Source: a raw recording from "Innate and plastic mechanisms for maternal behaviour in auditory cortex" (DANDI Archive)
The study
The authors image excitatory or inhibitory neurons in the auditory cortex of female mice while playing pure tones, recorded pup distress calls, or calls morphed to be faster or slower. They compare mice with and without pup experience to ask how much of the cortex's sensitivity to pup calls is innate and how experience and oxytocin shape it.

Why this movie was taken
It is one recording of many, from mouse NV63 (C57BL/6), a pup-naive virgin female at baseline; she was later co-housed with a mother and litter during playback of slowed calls. Pure tones in half-octave steps were played; sound times are not stored. One grey panel shows a calcium indicator (type not recorded) in excitatory neurons; a cell brightens as calcium rises with firing. The clip is a 58.62 s excerpt of a longer recording, about 0.26 s per frame, in a centred 5-frame (1.3 s) running mean with slight smoothing and fixed contrast. Brief events are therefore blurred in time. Motion and bleaching are not corrected; fine flickering grain is photon noise. Scale and depth are not recorded; orientation may be rotated or mirrored. It was not chosen for its content and may be uneventful.

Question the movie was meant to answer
Which excitatory cells, if any, change in brightness while tones are played to a pup-naive female, and when?

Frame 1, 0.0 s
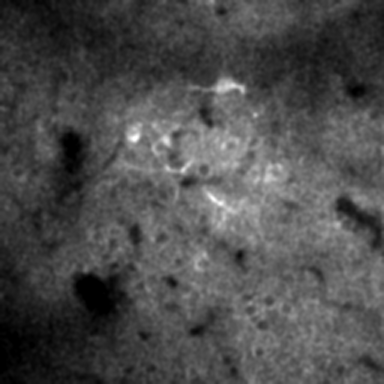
This is a patch of auditory cortex in a living mouse, where excitatory neurons, mostly pyramidal cells, receive sound-driven input from thalamus and from neighbouring cortical cells. When a tone falls within a neuron's receptive field and drives it to spike, voltage-gated channels admit calcium. The indicator brightens within a fraction of a second and then fades as calcium is pumped out. In other mouse recordings, nearby cells often prefer different tones and respond unreliably, so a sparse, scattered pattern would be expected here. The experiment asks which cells tones recruit before this female has any pup experience.

At the start, most of the signal is diffuse neuropil, the mesh of fine dendrites and axons, and few somata stand out. Several central cells form rings, since the indicator fills cytoplasm but is largely kept out of the nucleus. One compact cell is much brighter, as are a body with processes and some short neurite segments. A single frame cannot tell whether these are active, strongly expressing or, in the compact cell's case, unhealthy and calcium-loaded. The large dark gaps are probably blood vessels, which carry no indicator and shadow tissue below; the small dark discs are probably unlabelled cells or nuclei of dim ones. Only change over time will reveal firing.

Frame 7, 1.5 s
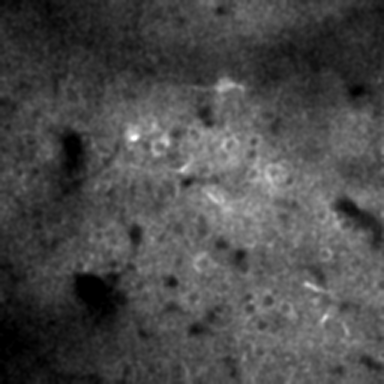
Calcium is probably passing through several thin neurites in turn, while no cell body shows a clear firing transient. The bright central segments strengthen together until about 0.8 s and then fade together, as branches of one neuron could. In pyramidal cells of visual cortex, sibling apical branches share most of their calcium transients (PMC6974354). As they fade, three short segments rise among the cells on the far side, peaking near 1.5 s, and a small spot beyond the central cluster disappears. The body with processes also begins to dim.

A slip along the depth axis could make such an exchange, because axial motion of a few microns changes thin processes far more than somata (PMC7318612). The surroundings give it little support here: the rings, unlabelled discs and neuropil around both sets of neurites keep their pattern to within the noise, and the tissue hardly shifts sideways. Calcium is therefore the better reading, though not a proven one.

The compact bright cell holds steady, so its brightness still cannot be read as a tone response.

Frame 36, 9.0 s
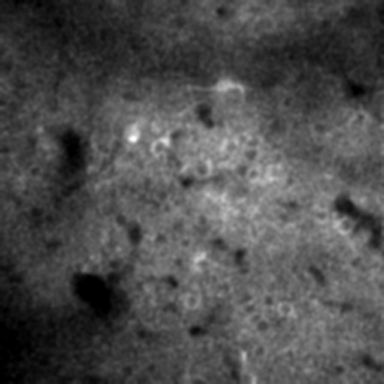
Thin neurites probably carry the clearest calcium signals here, each lighting briefly and alone. The three far-side segments are gone by 2.8 s. At about 6 s a different segment near a small vessel brightens abruptly and fades within roughly a second, and another lights at the field's edge by 9.0 s. Both rise faster than they fall, the usual shape of calcium entering quickly and being pumped out more slowly. The tissue around the segment near the vessel keeps its pattern, so brief calcium entry into single dendrites or axons fits better than a new section, although a thin process can be lost through a very small depth change.

The body with processes behaves differently: it fades and returns three times, near 3.6, 6.4 and 9 s. These slower swings could be repeated bouts of calcium in that cell or dendrite. Small movements of the tissue could also contribute, and its surroundings do not settle which.

No soma shows a convincing transient, although the lower-central cell is slightly brighter by 9.0 s. The compact cell stays bright throughout, which fits strong expression or sustained calcium loading better than brief tone responses.

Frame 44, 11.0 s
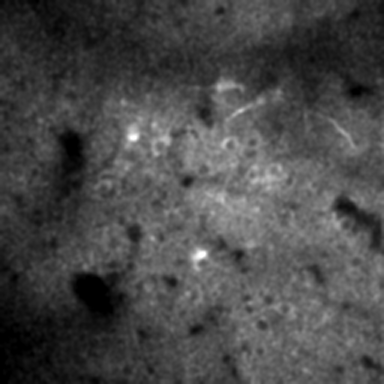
The lower-central cell is probably firing, giving the clearest somatic brightening so far. From about 10.0 s it climbs to nearly three times its resting brightness above the surrounding neuropil and is one of the brightest structures by 10.8 s. The extra signal sits in a compact patch on one side of the faint ring, so either one part of the cell's cytoplasm or a separate cell against it is filling with calcium.

A long oblique neurite and a thin far-side one rise within about 0.3 s of it. They could be branches of active neurons driven by the same input, or dendrites of this cell, although no connection is visible. The edge neurite fades as they rise. An axial shift could in principle exchange these thin processes, but the rest of the tissue matches its average appearance as closely as at any time so far, and the central ring keeps its brightness.

The decay will be the next test of firing. With no sound times, even a true transient could not be assigned to a tone.

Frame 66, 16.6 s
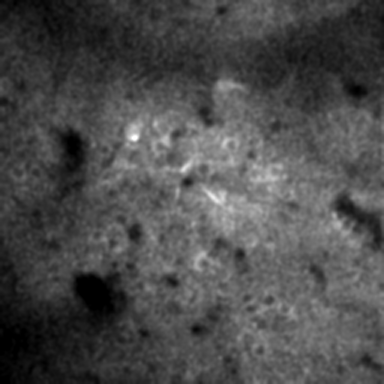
The lower-central cell probably did fire around 10 to 11 s, and its calcium was then cleared: most of its extra brightness is gone by about 12 s, leaving a dim hooked soma at the same place through 16.6 s. The ringed cells beside the compact cell and in the centre keep nearly the same outlines, so this passes the test set earlier and favours a calcium transient over a depth shift. The oblique and far-side neurites fade with it under those stable somata, which fits branches that shared the same bout of activity.

The segment near the small vessel that lit at about 6 s lights again at 14.8 s, in the same place and shape, and is gone by about 15.6 s; a few other spots flash with it. At 16.6 s the set of segments around the small central gap returns, as at the start of the clip. The same branches recur while the surrounding tissue keeps its pattern, so repeated calcium entry into particular dendrites or axons is the better explanation. No other soma shows a clear transient, and no tone can be linked to these events.

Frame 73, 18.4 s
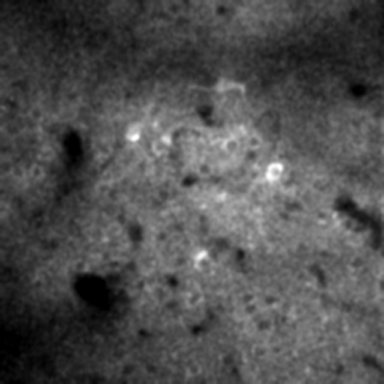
A ringed neuron across the field from the compact cell probably fired, giving the strongest candidate calcium transient so far. Its soma is already visible as a dim ring by 17.9 s, then brightens steeply through 18.4 s while keeping its outline and dark nucleus. That fits calcium rising in the cytoplasm of a cell already in section, with the indicator still excluded from the nucleus.

The lower-central cell brightens again over the same moments, in the same compact patch beside its ring that lit near 11 s. The two may share input, perhaps from one tone, but coincidence is possible and the running mean blurs their onsets. The oblique and far-side neurites that lit with the lower-central cell near 11 s stay dark this time, so they are not tied to every burst of it.

The neurites around the central gap fade by about 18 s, and the body with processes starts to brighten by 18.4 s. The tissue also slides sideways, but by less than a tenth of a soma's width, too little to explain the steep somatic rise. Its decay will be the next test.

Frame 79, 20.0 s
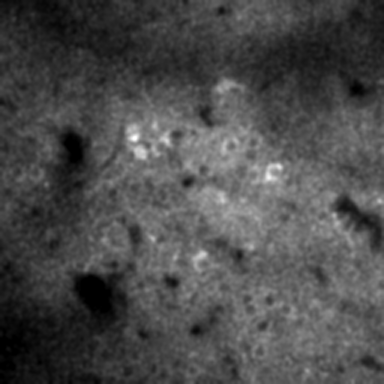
The ringed neuron now appears to be clearing calcium after a burst of firing. It stays near its peak, roughly four times its resting brightness above the neuropil, from about 18.7 to 19.2 s, then dims through 20.0 s while its soma stays in place and its nucleus becomes distinct again. This is the decay the earlier reading needed, and it strengthens the case for a true transient. The lower-central cell fades over roughly the same period, so both rose and fell nearly together. Shared input remains plausible, but it is unproven.

The whole field brightens by about a tenth around 18.9 s and the body with processes brightens too. Widespread activity in axons and dendrites could do this, as neuropil signals pool many processes (PMC5519560). But the compact cell brightens by a similar fraction, so a shared optical or blood-volume change is not excluded. Either is far too small to account for the ringed neuron.

A compact body beside the compact cell emerges at 19.2 s and is bright by 20.0 s, without a clear dark nucleus. It rises abruptly from nothing while its neighbours keep their outlines, so brief firing, or calcium in a thick dendrite, is more likely than a passing section.

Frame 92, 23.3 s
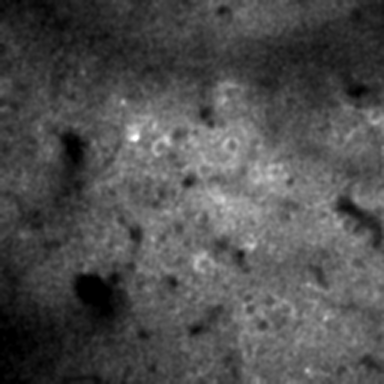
The ringed neuron has probably finished clearing its calcium load: it dims steeply by 20.5 s and is close to its neighbours by about 21.5 s, still in section as a faint ring through 23.3 s. The central ring stays recognisable throughout, so the full rise and return fit a somatic calcium transient better than a depth change. The lower-central cell stays dim, its outline becoming more ring-like.

The body beside the compact cell fades from about 20.5 s and is nearly gone by 21.0 s, leaving no ring. Its sharp rise and graded fall have the shape of a calcium transient. It covers only about half the area of the ringed soma and has no resting outline, so it may be a thick dendrite or the cap of a soma lying mostly out of the plane.

A spot with a thin process brightens from 20.5 to 21.5 s and is gone by 22.3 s, probably calcium in a neurite. Then, between 22.5 and 23.3 s, two of the far-side segments seen at 1.5 s return, along with other thin processes beyond the ringed neuron and toward the margin. The whole field also brightens slightly, so several fine processes may have been active at once.

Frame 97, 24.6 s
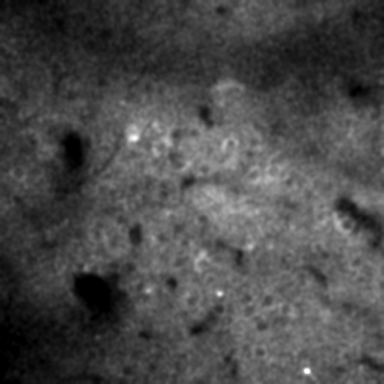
A few thin neurites give the best candidate calcium signals, while no soma shows a convincing transient. Two spots much smaller than a soma stand out. One appears below the lower-central cell by 23.8 s and stays through 24.6 s. The other, near the field's margin, is already faintly visible, dims slightly by 24.1 s, then brightens steeply through 24.6 s with a thin process attached. Calcium entering a dendrite or axon explains both rises well. A short central neurite, one of those around the small gap, also brightens and then fades by 24.6 s.

The tissue moves a little around 24 s, sliding sideways by only a small fraction of a soma's width as its fine pattern briefly departs from its usual appearance. A slight change of section may therefore help to explain why the lower-central cell looks more like a hook than a ring and why a neuron against the elongated far-side vessel looks clearer. It is less likely to produce two isolated bright spots, and the marginal one is still climbing as the tissue settles.

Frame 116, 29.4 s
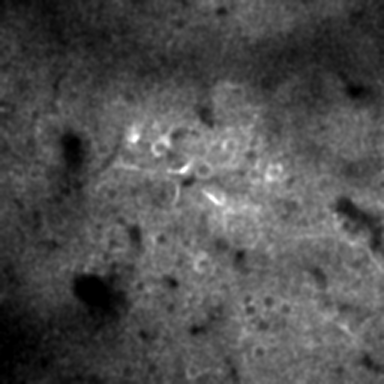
Calcium is probably entering several branches of one neuron together, with a small transient in the ringed neuron on top. From about 28.2 s the segments around the central gap, including a fine curved one, light up together and strengthen to 29.4 s. They repeat the pattern seen at the start and at 16.6 s. Such a set does not require broad, synchronous network activity, because branches of a single dendritic tree commonly share calcium transients (PMC6974354). A recurring depth could also bring them back together, but the rings and discs around them stay unchanged to within the noise.

The ringed neuron that fired at 18.4 s roughly doubles its brightness by 28.9 s with its nucleus still dark, and holds to 29.4 s. It was already in section, so a second, weaker transient is probable; its decay will matter. The whole field again brightens by several per cent.

Earlier, the two small spots faded, one by 25.3 s and the marginal one more slowly by 27.1 s, while another beside a small vessel came and went within about a second. These brief, separate signals fit calcium in neurites better than one movement of the tissue.

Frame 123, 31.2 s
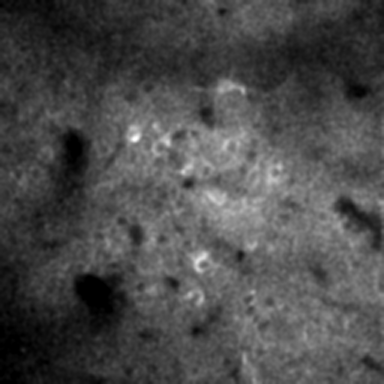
The lower-central neuron is probably firing again, although the tissue is moving as it brightens. Already a faint ring at 29.4 s, it starts to rise around 30.2 s and is among the brightest structures by 31.2 s, its nucleus still dark. This time the signal follows the ring itself, not the compact patch at its edge that lit near 11 and 18.7 s, so the two may be separate cells, or different parts of one. A neuron just below emerges over the same period as a partial ring. Shared input could drive both, but a new section could also reveal them together.

Movement is supported here: the tissue slides sideways by up to about a fifteenth of a soma's width and its fine pattern departs from its average. The central neurites fade progressively, and the body with processes returns by 31.0 s with its fine extension.

The ringed neuron has fallen back almost to its resting ring by 30.0 s, before most of this movement, which supports a small second transient at 29 s. The compact cell again shows a bright crescent against a dimmer remainder, which slightly weakens the idea that its nucleus is filled with indicator, as can happen in unhealthy cells.

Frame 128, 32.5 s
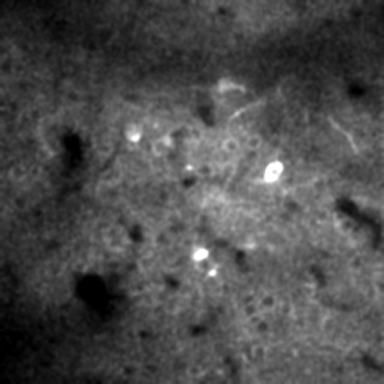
The ringed neuron is probably firing strongly, with calcium flooding a soma already in section. Faint through 31.7 s, it forms a bright ring by 32.0 s and by 32.5 s is the brightest structure in the field, its nucleus still a small dark centre. The running mean spreads this rise, so the true onset was probably more abrupt.

The lower-central ring and the neuron below dim by about 31.7 s. The compact body at that ring's edge, the same one that lit near 11 and 18.7 s, then surges within about 0.3 s of the ringed neuron, as does a smaller spot across the ring that had flickered faintly near 18.9 s. The oblique and far-side neurites that lit at 11 s return with them, and another spot brightens beside the dark central arc. The same processes have thus appeared with the same compact body twice, which favours a recurring group of co-active cells and dendrites.

The tissue was displaced most at about 31.7 s and is moving back as these signals rise, so some thin processes may be helped by the change of plane. Movement can hardly brighten one soma so much while the central ring stays dim. Sound or movement-related arousal could drive the group, but neither can be assigned.

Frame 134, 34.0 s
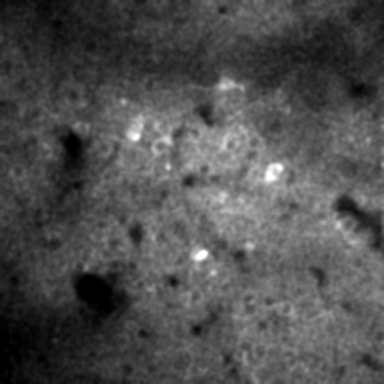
The ringed neuron probably reached the peak of a strong calcium transient and has begun clearing it. It brightens further to about 33.0 s, with short processes faintly visible at its edge, then dims from 33.5 s into an uneven ring that is still bright at 34.0 s. Nearby rings hold their outlines through the peak, which strengthens the case for firing. Its dark nucleus vanishes at the peak and returns as the cell dims, so cytoplasmic glare and display clipping explain the filled centre better than indicator entering the nucleus.

The compact body at the lower-central ring's edge shrinks only modestly, while the spot opposite loses more than half its brightness. The oblique and far-side neurites and the spot beside the dark arc fade over the same half second. Faster loss from thin structures than from somata fits calcium clearance, since dendrites are known to show quicker calcium decay than the soma (PMC6974354). The tissue also shifts sideways by a small fraction of a soma's width toward 34.0 s, so part of this shared dimming may be movement. The compact cell gains a faint upper extension at the same time.

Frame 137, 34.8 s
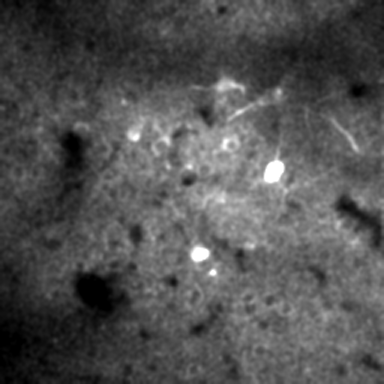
The ringed neuron is probably firing a second, stronger burst before calcium from the first has cleared, and the central ringed neuron is now probably firing too. The first soma, an uneven ring at 34.0 s, climbs again by 34.3 s and from 34.6 s clips so fully that its nucleus is hidden. A straight process runs from one pole, with a fainter, branching one near the opposite side, probably its dendrites. Back-propagating spikes are known to carry calcium into proximal dendrites, which could light these branches.

The central ring, steady until now, more than doubles its brightness by 34.8 s around a nucleus that stays darker than its rim. The compact body by the lower-central ring swells, and the small spot opposite it returns, as do the oblique and far-side neurites. So many structures rising within about half a second strengthens the case for shared drive.

The tissue is displaced slightly at this moment, and the whole field brightens by about a tenth. In other mice, small body twitches accompany arousal and are represented in the activity of some auditory-cortex neurons (PMC13326863), so motion and firing may have a common cause. Movement alone would not selectively brighten these somata so strongly.

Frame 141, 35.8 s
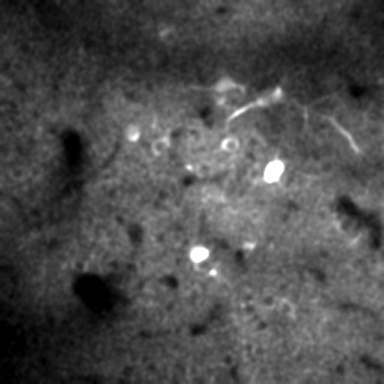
The central ringed neuron is probably firing alongside the ringed neuron, which still holds a heavy calcium load. By about 35.3 to 35.6 s the central ring reaches more than three times its earlier brightness above the neuropil while its nucleus stays darker than the rim. Its place and outline do not change, and it was already in section, so calcium entry fits much better than sharper focus.

The ringed neuron's soma stays clipped through 35.8 s, so a plateau, a further rise or early decay cannot be told apart. Its straight process shortens and the branching one fades between 35.3 and 35.8 s, probably because thin dendrites clear calcium faster than the soma. The lower-central compact body also stays clipped, and the small spot beside it persists, though it is starting to dim.

The oblique process strengthens and now shows a club-shaped end, perhaps a dendrite widening toward a soma at the edge of the section. A branching neurite stands out on the far side, and a hazy patch brightens across the broad dark band. This is the widest recruitment so far, which strengthens the case for shared drive without identifying it as sound, arousal or a local network event.

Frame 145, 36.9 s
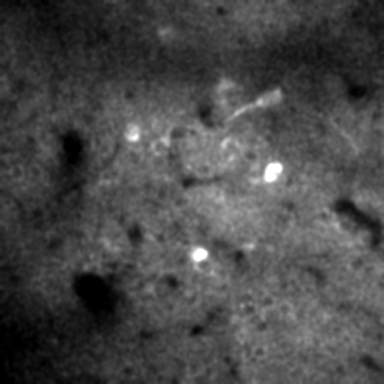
The ringed neuron and its companions are probably starting to clear calcium. Its soma shrinks from 36.3 s and is notched on one side by 36.9 s, perhaps where the dark nucleus is re-emerging, yet most of it still clips, so its calcium load remains high. The lower-central compact body shrinks more gently, and the small spot beside it fades to reveal a faint ring between them. The central ring loses most of its extra brightness by 36.9 s and looks like a dim arc.

The order of loss fits clearance after shared firing. The far-side and branching neurites go first and the small spot next, while the oblique process with its club-shaped end and the two brightest somata last longest. Dendrites are known to show faster calcium kinetics than somata (PMC6974354), and a larger load takes longer to clear.

Movement is less needed as an explanation: the displacement seen near 34 s has largely reversed, and the general pattern of rings and discs is returning to its usual appearance. The body with processes also dims, which could be calcium, a slight change of section or both.

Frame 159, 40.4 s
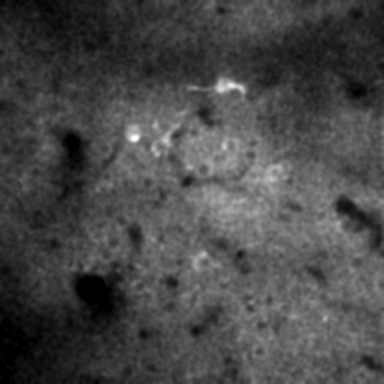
The ringed neuron and the compact body at the lower-central ring have probably cleared most of their calcium, which supports the reading that both fired strongly. The ringed neuron dims fastest between 36.9 and 38.1 s, when its dark nucleus reappears, then pauses near 39 s before sinking to a faint ring by 40.4 s. The compact body falls alongside it to a weak, partly ring-like soma. The oblique process and its club-shaped end fade over the same period, and the central ring is back at its resting level by about 37.4 s. The central and compact-side rings hold while the two active cells keep dimming, the test set earlier. Their parallel decline fits shared drive without proving it.

The small spot beside the dark central arc, which had brightened during both bursts, lights again by 38.1 s and is much fainter by 39.9 s. Brief neurite calcium is plausible because its neighbours stay stable.

The body with processes then brightens to one of its highest levels by 40.4 s with fine extensions, as a branching neurite appears near the compact cell. The ringed and lower-central cells do not join in. Calcium in these processes is plausible, but the tissue shifts slightly too, so a change of section remains possible.

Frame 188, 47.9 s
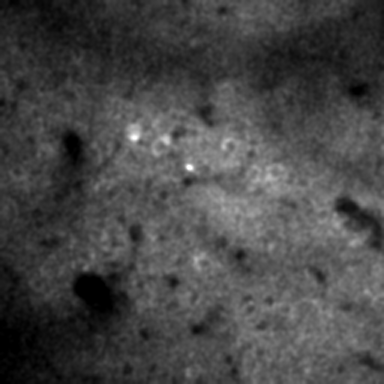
The ringed neuron probably fires once more, briefly and weakly, in an otherwise quiet stretch. Between about 44.8 and 46.1 s its ring roughly doubles in brightness around a dark nucleus, then returns to its resting level by about 46.8 s. The ring beside it and the central ring change little, so this is better explained by a few spikes than by a new section. Allowing for the running mean, the event itself may have lasted well under a second. The lower-central cell does not join it.

The spot beside the dark central arc, much smaller than a soma, rises modestly near 46 s and then becomes the brightest point in the field by 47.9 s. It is the structure that lit at 38.1 s. The central and compact-side rings nearly hold their outlines during this rise, which favours recurring calcium entry over a new section. A dendrite running perpendicular to the plane, perhaps an apical one, would appear as such a dot, though a small depth change could still contribute.

The body with processes loses its extensions and is only a faint patch by about 43.0 s, and the branching neurite near the compact cell disappears. Any tones played recruited little detectable somatic firing.

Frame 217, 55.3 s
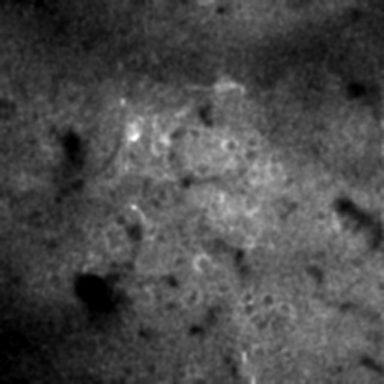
The excitatory somata stay mostly quiet, apart from a brief movement of the tissue and a few active neurites. The clearest displacement of the clip comes at about 48.4 to 49.2 s, yet even then the tissue slides by less than a tenth of a soma's width. The spot beside the dark central arc fades and the central ring opens into an arc during it, so the loss of the spot is weaker evidence for calcium clearance than its rise was for entry. After about 49 s the spot does not return.

A curved neurite beside a small vessel shows at 49.1 s, during the displacement, and is gone by 50.4 s. It returns in the same shape at 55.3 s, when the tissue lies at a different sideways position. At 55 s a short neurite at the field's margin, seen before at 9.0 and 31.5 s, also returns. The body with processes, the compact cell's upper extension and neurites near it brighten with it. Their joint appearance could be shared activity or a slight change of depth. The surrounding rings and discs give no sign of a large shift.

The ringed neuron does not surge, and the lower-central cell remains a dim hook, so neither repeats its earlier transient.

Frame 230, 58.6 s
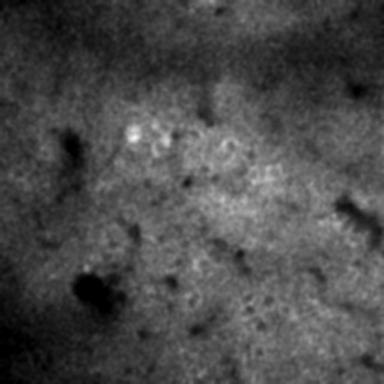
The excitatory somata stay quiet to the end of the clip, as the neurites that lit at 55.3 s fade. The curved neurite and the spot near the compact cell are gone by about 56.5 s, while the body with processes and the margin neurite dim more gradually over the next second. A tiny spot beyond the compact cell does the opposite: it strengthens as they fade, stays clear to about 57 s and is nearly gone by 58 s. These unequal time courses fit separate calcium signals in fine processes better than one depth change, although thin processes could still be crossing the plane. The lower-central cell also dims from a hook to a faint patch near 57 s, for which a slight shift of the tissue is a likely cause. The compact cell remains bright and rounded, so nothing links it to tones.

Across the clip, the ringed neuron and the compact body at the lower-central ring are the best firing candidates, with the central ring near 35 s close behind. Such sparse, clustered activity is plausible for tone-driven cortex, but without sound times it could equally be spontaneous or arousal-related.

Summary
Excitatory neurons in auditory cortex integrate thalamic and local cortical input. Spiking admits calcium, which brightens the indicator in the cytoplasm until the calcium is cleared. Here most somata stayed dim, and probable firing was concentrated in a few cells. A compact body at the edge of the lower-central ring fired around 10 to 11 s. The ringed neuron and that body rose together at about 18 s, peaked near 19 s and had largely recovered by 21.5 s. The ringed neuron rose weakly at about 29 s, and the lower-central ring and a neuron below it brightened by 31.2 s. The ringed neuron and the compact body then surged from about 32 s, dipped, and surged again from 34.3 s, joined by the central ring and several processes. They decayed by 40.4 s. The ringed neuron brightened once more, briefly, at about 45 s. Several neurites lit repeatedly with the same shape throughout. Rings, discs and neuropil mostly kept their pattern, and measured sideways movement was under a tenth of a soma's width, clearest near 31.7, 34 and 49 s. Small depth changes, to which thin processes are most sensitive, remain possible.

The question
The movie answers this partly. The ringed neuron is the best-supported responder, at about 18 to 21, 32 to 40 and, weakly, 29 and 45 s: its dim ring at 0.0 s is bright at 18.4 s, clipped at 35.8 s and faint again at 58.6 s. Lower-central structures brightened near 10 to 11, 18 to 20, 30 to 31 and 32 to 40 s; the 30 to 31 s event belongs to the ring and the others to the compact body at its edge. The central ring brightened more than threefold at about 34.5 to 37 s. A compact body beside the bright compact cell flashed near 20 s. Without sound times, none of this can be called a tone response. One naive animal also cannot show what is innate or changed by experience.

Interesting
1. The ringed neuron and the lower-central compact body brightened together near 18 s and twice from 32 s. They could share input from sound, arousal or a local network. The whole field also brightened by about a tenth near 19 and 34.6 s, but the compact cell did so too, so neuropil activity and an optical or blood-volume change are not separable. I am fairly confident that the two co-fired, but not of the cause. Motion-corrected, separately outlined traces could be compared with tone, pupil and movement records, and with shuffled data.

2. Groups of neurites recurred with the same shape: one around the central gap at 0.8, 16.6 and 29.4 s, and an oblique and far-side set at 11, 33 and 35 s, always with the lower-central compact body, though not at 19 s when that body also lit. Each group could be branches of one neuron. Because the tissue around them barely changed, I favour calcium over a recurring depth, with moderate confidence. Fast volumetric imaging with a calcium-insensitive second label would separate these.

3. The compact cell stayed bright from 0.0 to 58.6 s, with a bright crescent and a dimmer remainder. It could be overexpressing the indicator, calcium-loaded or unhealthy, though the uneven interior weakens the nuclear-filling idea. My confidence in any cause is low. A depth stack, repeat imaging over days and a nuclear marker would help.

